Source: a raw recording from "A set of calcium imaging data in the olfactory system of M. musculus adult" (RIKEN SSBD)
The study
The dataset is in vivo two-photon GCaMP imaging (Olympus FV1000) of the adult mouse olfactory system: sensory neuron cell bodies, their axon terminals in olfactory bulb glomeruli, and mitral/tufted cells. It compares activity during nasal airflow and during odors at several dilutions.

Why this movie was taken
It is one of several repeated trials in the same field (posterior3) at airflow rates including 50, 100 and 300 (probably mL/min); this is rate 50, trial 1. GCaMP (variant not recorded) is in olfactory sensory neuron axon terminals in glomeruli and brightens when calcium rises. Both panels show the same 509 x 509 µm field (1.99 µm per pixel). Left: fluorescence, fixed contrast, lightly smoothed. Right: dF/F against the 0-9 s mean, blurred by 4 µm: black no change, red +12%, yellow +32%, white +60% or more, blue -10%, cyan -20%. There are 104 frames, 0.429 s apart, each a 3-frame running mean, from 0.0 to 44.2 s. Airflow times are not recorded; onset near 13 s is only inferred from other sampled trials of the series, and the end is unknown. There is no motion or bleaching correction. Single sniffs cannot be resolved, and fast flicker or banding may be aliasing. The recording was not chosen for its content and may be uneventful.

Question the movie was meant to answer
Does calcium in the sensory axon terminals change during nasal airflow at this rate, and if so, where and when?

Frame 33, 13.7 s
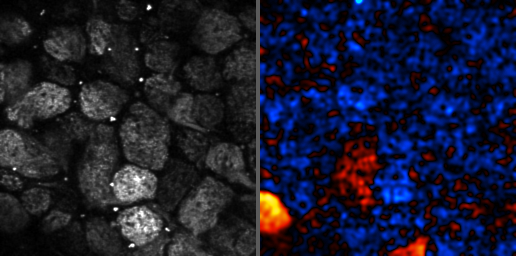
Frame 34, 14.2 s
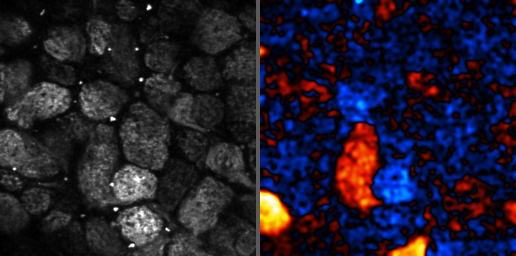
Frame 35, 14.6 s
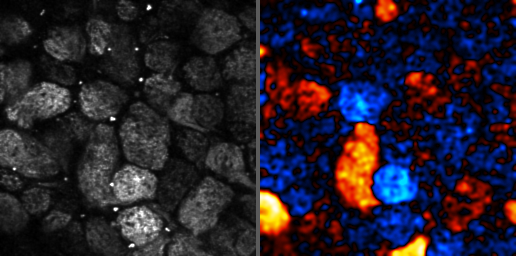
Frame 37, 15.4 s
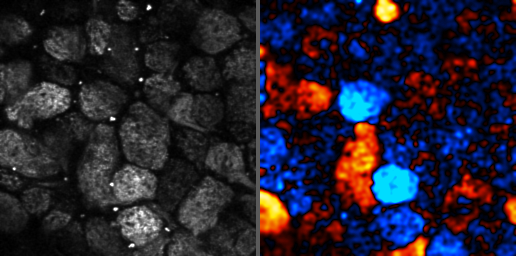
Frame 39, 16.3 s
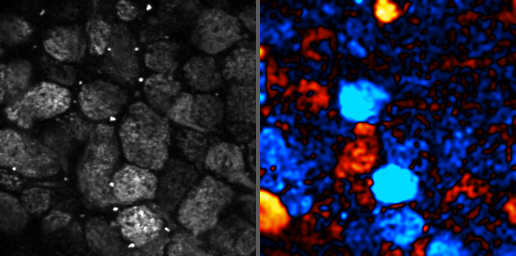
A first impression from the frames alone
Deep suppression of resting calcium during the probable airflow period. Seen: both glomeruli dim across their whole outlines, pass -20% on the dF/F map, and reach about 40% below resting fluorescence in the fluorescence image, while the gaps stay near baseline. Known: the terminals can only lose this much signal if they held considerable calcium-dependent fluorescence at rest. Inference: these receptor populations were probably firing tonically, and airflow reduced that drive, for example by clearing an ambient odor or changing how nasal air is sampled. The background asks about calcium changes, but simple mechanical excitation predicts rises, not losses this deep.

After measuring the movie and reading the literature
Airflow reversibly dims resting smell-nerve calcium signals
When air probably starts to flow through a mouse's nose, the nerve endings in two smell-processing units lose roughly a third of their resting calcium glow for about ten seconds and then recover; both dimmed in all six recordings examined of this one spot in the brain, though one dimmed only half as much at the highest airflow.

Each glomerulus gathers axons of sensory neurons carrying one receptor type, so a change confined to whole glomeruli concerns particular receptor populations. What cannot be tested here comes first: there is no cell-body recording of these receptors, no blocker, no calcium-insensitive marker, no no-airflow trial and no stimulus log. The cause is therefore open.

What is seen is firm. From about 13.7 s, the inferred airflow onset, two glomeruli darken over their whole outlines, to -39% and -41% on average, stay down until about 24 s, and recover with a time constant near 4 s. With the detector offset left in, the figure is nearer 28%. Internal texture is kept, shifts are sub-pixel, and touching glomeruli change in opposite directions, so focus and drift do not explain it. A small general dimming does exist in this trial: a gap region fell 12%, and single puncta were variable although their median fell only 6%. At least four more glomeruli lose 18-22%, so the first reader's 'two' is an undercount.

Both named glomeruli dim in 6 of 6 trials of this one field. The brighter loses 33-39% at rates 50, 100 and 300. The other loses 32-41% at 50 and 100, but only 17% in the one trial at 300. Nothing is claimed beyond this field.

By inference, these axons carry calcium at rest and airflow removes part of it. Local lateral inhibition fits poorly for the brighter glomerulus: excitation around it is 7 to 43 times larger at 300 than at 50, with no deeper loss. For the other the test is weak, and excited glomeruli do start slightly earlier. Reduced drive in the nose is favoured at about 60%, bulb inhibition at 28%. Ambient-odor clearing is possible but unproven, and several results speak against it acting alone: the second glomerulus's loss halves at 300, another turns from loss to gain, and a dim lower-left one turns from gain to a 69% loss in the single trial at 300. The whole-field pattern also repeats less well at 300 (alignment uncorrected).

The source paper, probably Iwata and colleagues 2017, was not readable; its Figure 1D may well plot this trial. The nearest opened paper, PMC6768483, reports mild airflow-related suppression of dorsal sensory input. Tonic, airflow-dependent glomerular activity is known, as are inhibitory odor responses. What remains new is the depth and constancy of the loss in identified glomeruli during airflow alone. I score it as a new case of a known kind.

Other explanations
1. Presynaptic (GABA-B/D2) inhibition in the bulb, about 28%. For: excited glomeruli start at 13.3-13.7 s, A and B at 13.7-15 s at rates 50-100 (the 3-frame mean limits precision); the adjacent tall glomerulus D rises. Against: positive change in A's surround is 0.11-0.72 in the four rate-50 trials, 1.98 at 100 and 4.75 at 300 (7- to 43-fold), with A unchanged; D is back near baseline by about 18-20 s at rate 50 while A and B stay down to 24 s. PMC7335155 (opened) cites evidence that GABA-B reduction is largely intraglomerular. B's surround grows far less (0.15-0.84 to 1.28), so the test is weak for B. Saturated inhibition, or inhibition from outside the field, is not excluded. Blockers not testable.
2. pH, haemodynamic or other calcium-independent fluorescence change, about 7%. Against: glomerulus specificity, no vessel pattern seen. Not excluded without a marker.
3. Focus, motion or displacement, under 3%. Against: kept texture, sharp borders, opposite signs in neighbours. The variable single puncta and small general dimming in 50_1 weigh slightly for it.
4. Bleaching or laser drift, under 2%. Against: recovery to within -8 to +4% in all six trials. A slow sag before onset exists but is 3-8%.
5. Undershoot after brief excitation: no clear preceding rise; A shows at most +6% at 13.3 s in 50_4, where it was already +4%. Events shorter than the running mean would be missed.

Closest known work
Nearest opened: PMC6768483 (PLoS Biol 2019). GCaMP6f in mouse OSN terminals with clean-air and vacuum flow changes: lateral, mainly ventral, glomeruli respond negatively to positive pressure change, and the dorsal bulb 'only shows mild response suppression'. Same: airflow alone, sensory terminals, suppression. Differs: wide-field z-scored breathing responses under air/vacuum switching. Left as new against it: a deep (about 28-40%), sustained loss of resting fluorescence in two identified glomeruli, 6 of 6 trials.
- PMC13116878 (opened): awake basal glomerular activity, reduced by nostril plugging; 30 s of clean air gave no significant group change, though some glomeruli moved up or down in these manipulations. Differs: ratio sensor, no deep airflow-induced loss; it weakens ambient odor as a large general contributor.
- PMC7335155 (opened): inhibitory odor responses more easily detected in glomeruli than in OSN somata. Differs: odors.
- PMC4826873 (opened): odor-evoked inhibition of rat sensory neurons. Differs: odors, not bulb.
- PMC7378796 (opened): sniff-locked OSN signals; no airflow suppression in passages read.
- PMC12506969 and PMC9352350 (opened): nothing matching in passages read.
- Inagaki 2020, Xu 2020 and Iwata 2017 are known only by citation, not read. PMC6596515 (Wu 2017, airflow patterns) was not available.

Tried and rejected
Could processing have produced it? The 3-frame running mean only smears timing by about 0.4 s; blurring cannot create sharp whole-glomerulus losses; the fixed contrast and detector offset change the percentage (28 vs 40%) but not the presence, which is visible in the left panel itself. Rejected by measurement: display clipping, saturation, focus shift, drift, bleaching, repeated frames. Resting brightness does not clearly predict depth (Spearman -0.10 to -0.31). Scaling with local excitation was not supported for A and is weak for B. Field displacement of 4.7 px at rate 300 was found and corrected; A and B held, but K changed from a small to a +9% mean rise, and the first-pass ROI values for rate 300 should not be used. The lower-left glomerulus is dim (8-16 display units), so its percentages are inflated. Region counts from watershed are not glomerulus counts. Its Pearson correlations can be driven by one strong region. Some automatic onset times for weak glomeruli (for example K at 12.4 s in 50_3) are unreliable.

